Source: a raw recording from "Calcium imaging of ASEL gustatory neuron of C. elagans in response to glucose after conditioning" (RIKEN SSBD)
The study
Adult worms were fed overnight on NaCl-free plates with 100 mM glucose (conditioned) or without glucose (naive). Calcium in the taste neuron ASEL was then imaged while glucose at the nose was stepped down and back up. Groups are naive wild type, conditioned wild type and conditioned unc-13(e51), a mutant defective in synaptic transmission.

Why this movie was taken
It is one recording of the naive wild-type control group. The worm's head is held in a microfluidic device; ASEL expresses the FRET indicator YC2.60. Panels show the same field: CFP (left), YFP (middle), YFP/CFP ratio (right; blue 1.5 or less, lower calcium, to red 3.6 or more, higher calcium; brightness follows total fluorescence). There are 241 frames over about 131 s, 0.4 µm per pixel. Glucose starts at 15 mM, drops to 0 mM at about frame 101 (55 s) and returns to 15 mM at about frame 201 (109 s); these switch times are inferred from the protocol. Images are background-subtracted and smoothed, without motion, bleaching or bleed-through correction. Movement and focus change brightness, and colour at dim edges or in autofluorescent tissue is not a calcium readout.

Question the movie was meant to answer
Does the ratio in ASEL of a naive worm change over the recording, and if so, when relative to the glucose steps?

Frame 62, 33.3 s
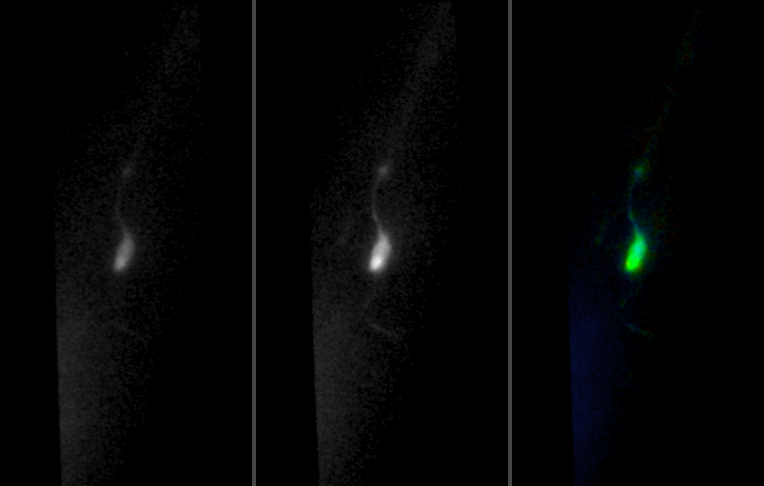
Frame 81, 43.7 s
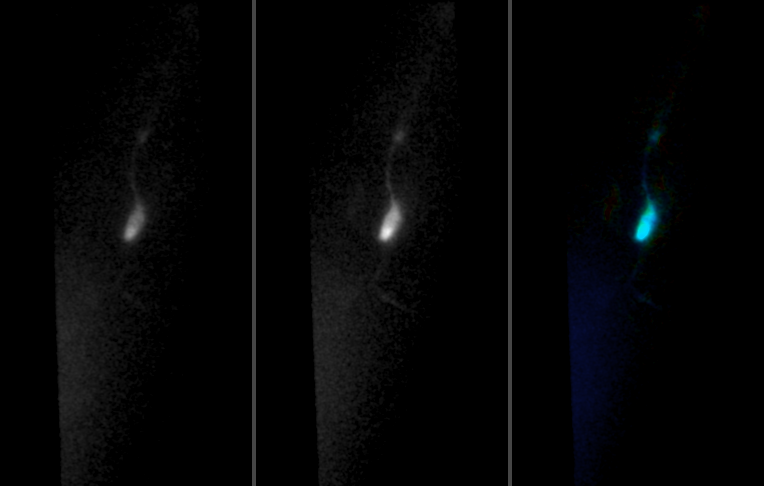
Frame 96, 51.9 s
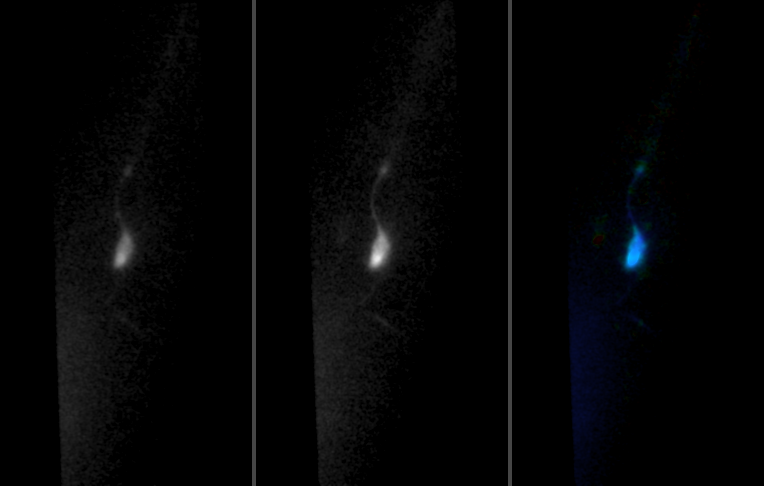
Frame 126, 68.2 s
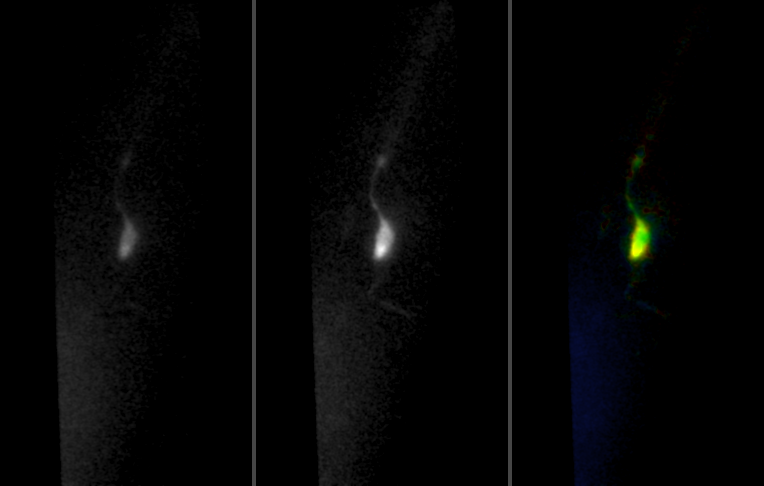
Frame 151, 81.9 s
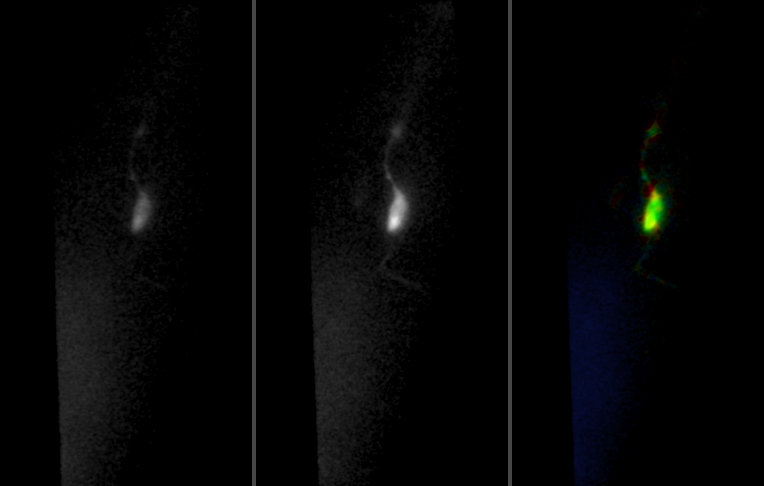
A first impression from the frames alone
Naive ASEL, known as a NaCl ON cell, makes an apparent OFF response to glucose removal. Seen: the soma leaves its floor (about 1.8 at 54.6 s) within about half a second of the inferred switch, reaches about 3.5 by 57 s and stays high to 62.8 s. CFP dims while YFP brightens. Three other naive worms noted from the dataset start to rise at the same frame. Established: ASEL is usually described as activated by NaCl increases. Inference: a decrease in another solute, a co-varying osmotic or flow change, or synaptic input drives it without glucose conditioning. The sign is unexpected, and the worm is a control, so conditioning is not needed for a removal response.

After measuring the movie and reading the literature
Salt-sensing neuron switches on when glucose is removed
In worms never trained on glucose, calcium in the left salt-taste neuron ASEL rises quickly when glucose at the nose is due to be washed away (4 of 4 such movies); the paper these movies come from already reports this.

ASEL, the worm's left salt-taste neuron, is described as switching on when NaCl and some other ions rise. The first reader saw it switch on in a naive control worm when glucose was removed. That holds up.

The limits come first. There is no valve log, no buffer-to-buffer movie and no naive unc-13 worm, so these movies show timing, not cause.

What is seen: the cell-body YFP/CFP ratio sat at 1.81, rose from frame 102, was halfway by 103 and peaked at 3.51 at frame 107. CFP fell 37% while YFP rose 25%. A fixed disc without saturated pixels gives the same rise, 1.83 to 3.39, as does local background subtraction. The movies are aligned, smoothed single-worm images, with no projection or averaging over worms. Frame-wise background subtraction and ratio display could shift absolute values, but they could not move the two channels in opposite directions in the cell at the same frame in 6 of 6 movies. Tissue behind the cell brightened in this worm, with its own ratio falling, the wrong direction to explain the signal.

It repeats in 5 of 5 other movies: three naive, one conditioned and one conditioned unc-13. The rise at the switch is the largest in the movie in 5 of 6; in the conditioned wild type a later rise is bigger. So conditioning is not needed (4 of 4 naive), while independence from synaptic release rests on one conditioned mutant here and twelve in the paper.

Evidence that complicates the reading: this worm was active before the step, naive 7 crept up slightly early, and calcium relaxed well before glucose returned in naive worms and the mutant. Two of six movies also show a small rise as glucose returns, in one of them almost half the size of the main rise. Switching itself may therefore contribute. I put a real glucose-removal response at about 85%. The buffer is adjusted to 350 mOsm with glycerol, which argues against an osmotic cause without closing it, and the paper says ASER does not respond. Direct sensing is untested; the authors keep peptide input open, and peptide-driven ASEL responses to odour removal are known.

None of this is new. The paper, PMC10503759, found by search, states in its abstract that ASEL activity increases when glucose decreases. Fig 2C and 2D, by their captions, plot the naive (n = 14), conditioned and unc-13 responses, and the Discussion states the opposite signs for glucose and sodium. The "unexpected" sign is a central published result, so interest as a discovery is low.

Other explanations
1. Switch, flow or pressure effect: about 8%. For: upward blips of about 0.25 at f200-201 in naive 14 and 4 (2 of 6; naive 7 marginal at 0.08; absent in 3). Against: far smaller than the f101 rise in naive 4, but almost half of it in naive 14 (0.25 against 0.55); ASER does not respond in the paper. Deciding test (buffer-to-buffer) cannot be run.
2. Osmotic step: about 5%. Methods adjust the buffer to 350 mOsm with glycerol; separate matching of both solutions is not stated in the passage read.
3. Peptide or other unc-13-independent input: about 35%, as a route for the same response. Benzaldehyde removal drives ASEL through AWC peptides, unc-13 not required, peaking at about 5.5 s; here half-rise takes about 1 s, but the peak takes about 3 s or more, so timing favours direct sensing only weakly.
4. Spontaneous activity: under 1% for the group, given the movie's largest rise at the same frames in 5 of 6; possible contribution in any single worm.
5. Motion, focus, bleaching, saturation or masking: under 1%.

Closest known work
PMC10503759 (opened): the same recordings' experiment and the same result, including naive worms and the opposite sign to Na+. Nothing is left as new in the observation.
PMC4577979 (opened): ASEL activated by benzaldehyde removal through AWC peptides; OFF sign the same, stimulus an odour, slower peak.
PMC8429449 (opened): ASEL responds to NaCl increases, ASER to decreases; no glucose in passages read.
PMC6401061 (opened): NaCl-driven cilium-to-soma signalling in ASEL; stimulus and sign differ.

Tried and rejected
Dendrite-before-soma: rejected as below frame resolution (half-rise leads 0.4 naive 5, 0.5 naive 7, 0.2 unc-13, 0.0 conditioned 5; naive 14 and 4 unusable).
Switch transient at f201: 2 of 6 clear, 1 marginal, 3 absent; kept as a caveat.
Tissue control: in the other five movies posterior patch changes are within about 5% in either channel; main movie +28% CFP, +16% YFP, wrong direction to explain the soma.
Tracking: one soma-mask failure, unc-13 f230, outside the window used.
Naive versus conditioned maintained level: 4 versus 1 worm, too few to test.
Corrected from my first draft: mask area is not "nearly constant", and decay is not due only to glucose return.

